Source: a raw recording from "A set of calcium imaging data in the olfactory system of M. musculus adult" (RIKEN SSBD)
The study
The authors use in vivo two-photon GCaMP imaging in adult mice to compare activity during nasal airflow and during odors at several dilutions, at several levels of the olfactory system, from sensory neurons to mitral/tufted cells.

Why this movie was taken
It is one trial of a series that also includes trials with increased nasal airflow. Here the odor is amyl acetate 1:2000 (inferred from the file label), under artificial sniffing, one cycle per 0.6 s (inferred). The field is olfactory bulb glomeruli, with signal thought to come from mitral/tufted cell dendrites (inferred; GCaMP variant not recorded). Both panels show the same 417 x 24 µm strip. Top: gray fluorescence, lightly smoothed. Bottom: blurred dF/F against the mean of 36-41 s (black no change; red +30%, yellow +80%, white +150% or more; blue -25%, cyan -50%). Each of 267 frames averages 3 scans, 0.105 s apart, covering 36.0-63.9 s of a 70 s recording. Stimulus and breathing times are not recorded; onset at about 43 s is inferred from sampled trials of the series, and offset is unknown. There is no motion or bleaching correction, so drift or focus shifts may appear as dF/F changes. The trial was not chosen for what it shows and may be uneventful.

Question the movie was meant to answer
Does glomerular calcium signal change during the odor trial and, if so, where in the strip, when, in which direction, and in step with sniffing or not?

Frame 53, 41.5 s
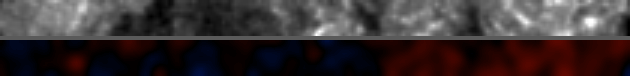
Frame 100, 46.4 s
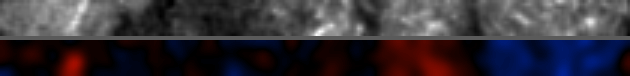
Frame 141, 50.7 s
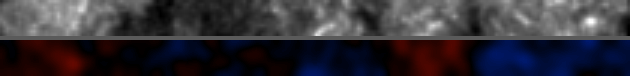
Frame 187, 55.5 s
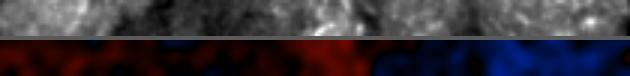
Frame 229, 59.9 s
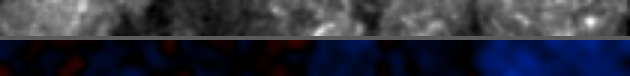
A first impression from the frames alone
Odor appears to recruit a silent glomerulus half a sniff cycle out of phase with the airflow-following one. Seen: the opposite-end tuft shows no sniff rhythm before about 44 s. It then pulses on most sniffs until about 55.6 s. It is high when the inner tuft is at or below baseline (47.1, 49.5, 51.9 s) and lower when the inner tuft peaks (48.7, 51.1 s). Established: odor input and airflow-driven input can occupy different phases of the sniff, and mitral and tufted cells also differ in phase. Inference: within one strip, an odor-only glomerulus reports late and an airflow-sensitive one early, so relative timing could tell downstream cells which kind of input drove the tuft. The unusual part is that the phase appears and disappears with the presumed odor, which argues against rhythmic motion. A late phase set by feedforward inhibition fits equally well.

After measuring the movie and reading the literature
Odor wakes one glomerulus half a sniff late
In one odor trial, one patch of mouse smell-brain tissue that barely follows airflow begins to pulse once per sniff, about 0.3 s (half a sniff) behind a neighbouring patch that pulses with airflow alone; it did not do so in the one trial opened in which airflow was increased instead.

What cannot be tested comes first: there is one odor trial, no blank, no second dilution or sniff rate and no breathing record. That odor causes the change is inferred, and its mechanism is untested.

In this trial the two right-hand tufts rise and fall with every 0.6 s sniff before any odor is expected. The left tuft hardly does: 1.2% modulation against 12% in the inner tuft. From about 44 s its mean rises by 7% and it pulses at 4.7% until about 55.6 s, then returns to 1.1%.

The pulses are late. They lag the inner tuft by 189 degrees (95% interval 183-197), and 19 of 19 sniffs fall within a quarter cycle of antiphase, with or without filtering and in both panels. Left peaks follow 20 inner peaks by 0.24-0.36 s. On the first sniff the delay is 0.21 s by baseline-subtracted peak, 0.25 s by raw peak and 0.31 s by threshold. A latency of 0.2-0.3 s would look like antiphase at this rate; inhibition is neither required nor excluded.

A trial of increased airflow in the same strip (image correlation 0.99) is the available control. The inner and outermost tufts rise by 32% and 17%, but the left tuft's mean does not change, and 4 of 19 sniffs are near antiphase. Averaging three scans could blur timing by about 0.1 s but cannot invert a 0.6 s rhythm; smoothing, gamma and the excerpt affect both trials alike; in-plane motion predicts under 0.1%. Axial motion was not measured directly.

Several measurements go against the wider reading that odor reports late and airflow early. Only 1 of 4 tufts is odor-recruited without airflow sensitivity. The inner tuft is odor-excited too, and its odor-added component precedes the left tuft's by only 0.21 s. The middle tuft lags the inner by 96-126 degrees in all five non-odor epochs, one of them not significant. The dark surround brightens near 43.66 s, before either tuft, and the weak non-odor rhythm shows the left tuft was not wholly silent.

The nearest opened paper, PMC6597857, reports glomerulus- and odor-specific latencies under artificial inhalation; PMC7378796 reports opposite sniff phases of tufted and mitral cells. What is left is one example against a standing airflow rhythm. Iwata and colleagues 2017, the likely source, is titled for odor phase coding on a mechanosensory basis, but could not be opened. This is a clear example of a known kind.

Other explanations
1. Feedforward or lateral inhibition sets the phase: about 35% as a contributor, untested. No cycle-by-cycle coupling of left pulse size to inner peak (rho 0.08, p 0.76) or trough (rho 0.16, p 0.50), weak at n = 19. The early first-sniff delay does not exclude it. One sniff period cannot separate fixed delay from fixed phase.
2. Exhalation-phase or slower odor transport: about 20%, untested.
3. Different mitral/tufted mix: about 20% as a contributor, untested.
4. Motion or focus: <3% in-plane. The pulse map is uniform in phase, weakly follows brightness (r 0.24) and not edges (r -0.17), and the airflow trial has larger sniff-locked shifts without pulses. Axial motion is not directly measured, so about 5% overall.
5. Detector crosstalk or undershoot: <2%; neighbours swing as much or more without odor and no antiphase signal appears.
6. Spontaneous change or a non-odor effect of the trial: about 10%; one odor trial, no blank.
(Rivals 1-3 overlap with the best explanation: they are ways of producing a late odor response.)

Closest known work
Nearest opened: PMC6597857 Short & Wachowiak 2019 (opened): artificial inhalation, two-photon imaging of OSN and mitral/tufted cells; glomerulus- and odor-specific latencies, greater mitral/tufted diversity. Same: late versus early odor responses. Differs: 0.25 Hz single inhalations and rare clean-air responses, so no standing airflow rhythm. Left as new after it: only this example, one tuft late by half a 0.6 s sniff against an airflow-following neighbour.
Iwata 2017 (no PMC copy found, not opened; likely source): odor phase coding and airflow-driven activity; probably covers even that example's kind.
PMC7378796 Ackels et al. 2020 (opened): sniff locking; tufted and mitral cells at opposite phases. Same: opposing phases seen with GCaMP. Differs: by cell type, not input type; no odor recruitment in the passages read.
PMC8059884 Moran et al. 2021 (opened): variable glutamate onset latencies onto mitral/tufted dendrites, traced largely to OSN diversity.
PMC8578712 (opened): GABA-B block leaves inhalation-linked glutamate timing unchanged.
PMC12236928 (opened): early versus late odor-activated glomeruli within a sniff. Differs: awake, no airflow reference.
PMC13116878 (opened): airflow-driven basal activity differs among glomeruli.
PMC3610170 (opened): passages returned had nothing on phase.
PMC13330860 (opened): only its citation of Iwata was seen.
PMC3027679 (abstract only): nasal flow rate reshapes odor responses.

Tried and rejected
In-plane motion (registration, predicted intensity change, pulse map). Detector crosstalk (airflow trial). Fixed linear mixing of neighbours: left-inner correlation +0.19 before and after, -0.75 during. Cycle-wise inhibitory coupling: none found. Filter artefact: unfiltered fits agree. Display panel artefact: gray and dF/F panels agree. The bright line near x 70-80 px brightens slowly from about 41 s, before the presumed odor, and was kept out of the ROI; its cause is unknown. An odor-specific phase shift of the inner tuft: it delays 27 deg in the odor trial and 23 deg in the airflow trial, so it is not odor-specific. My earlier statement that the 0.31 s first-sniff delay matches the later lag was too strong: 0.21-0.31 s depending on the measure.

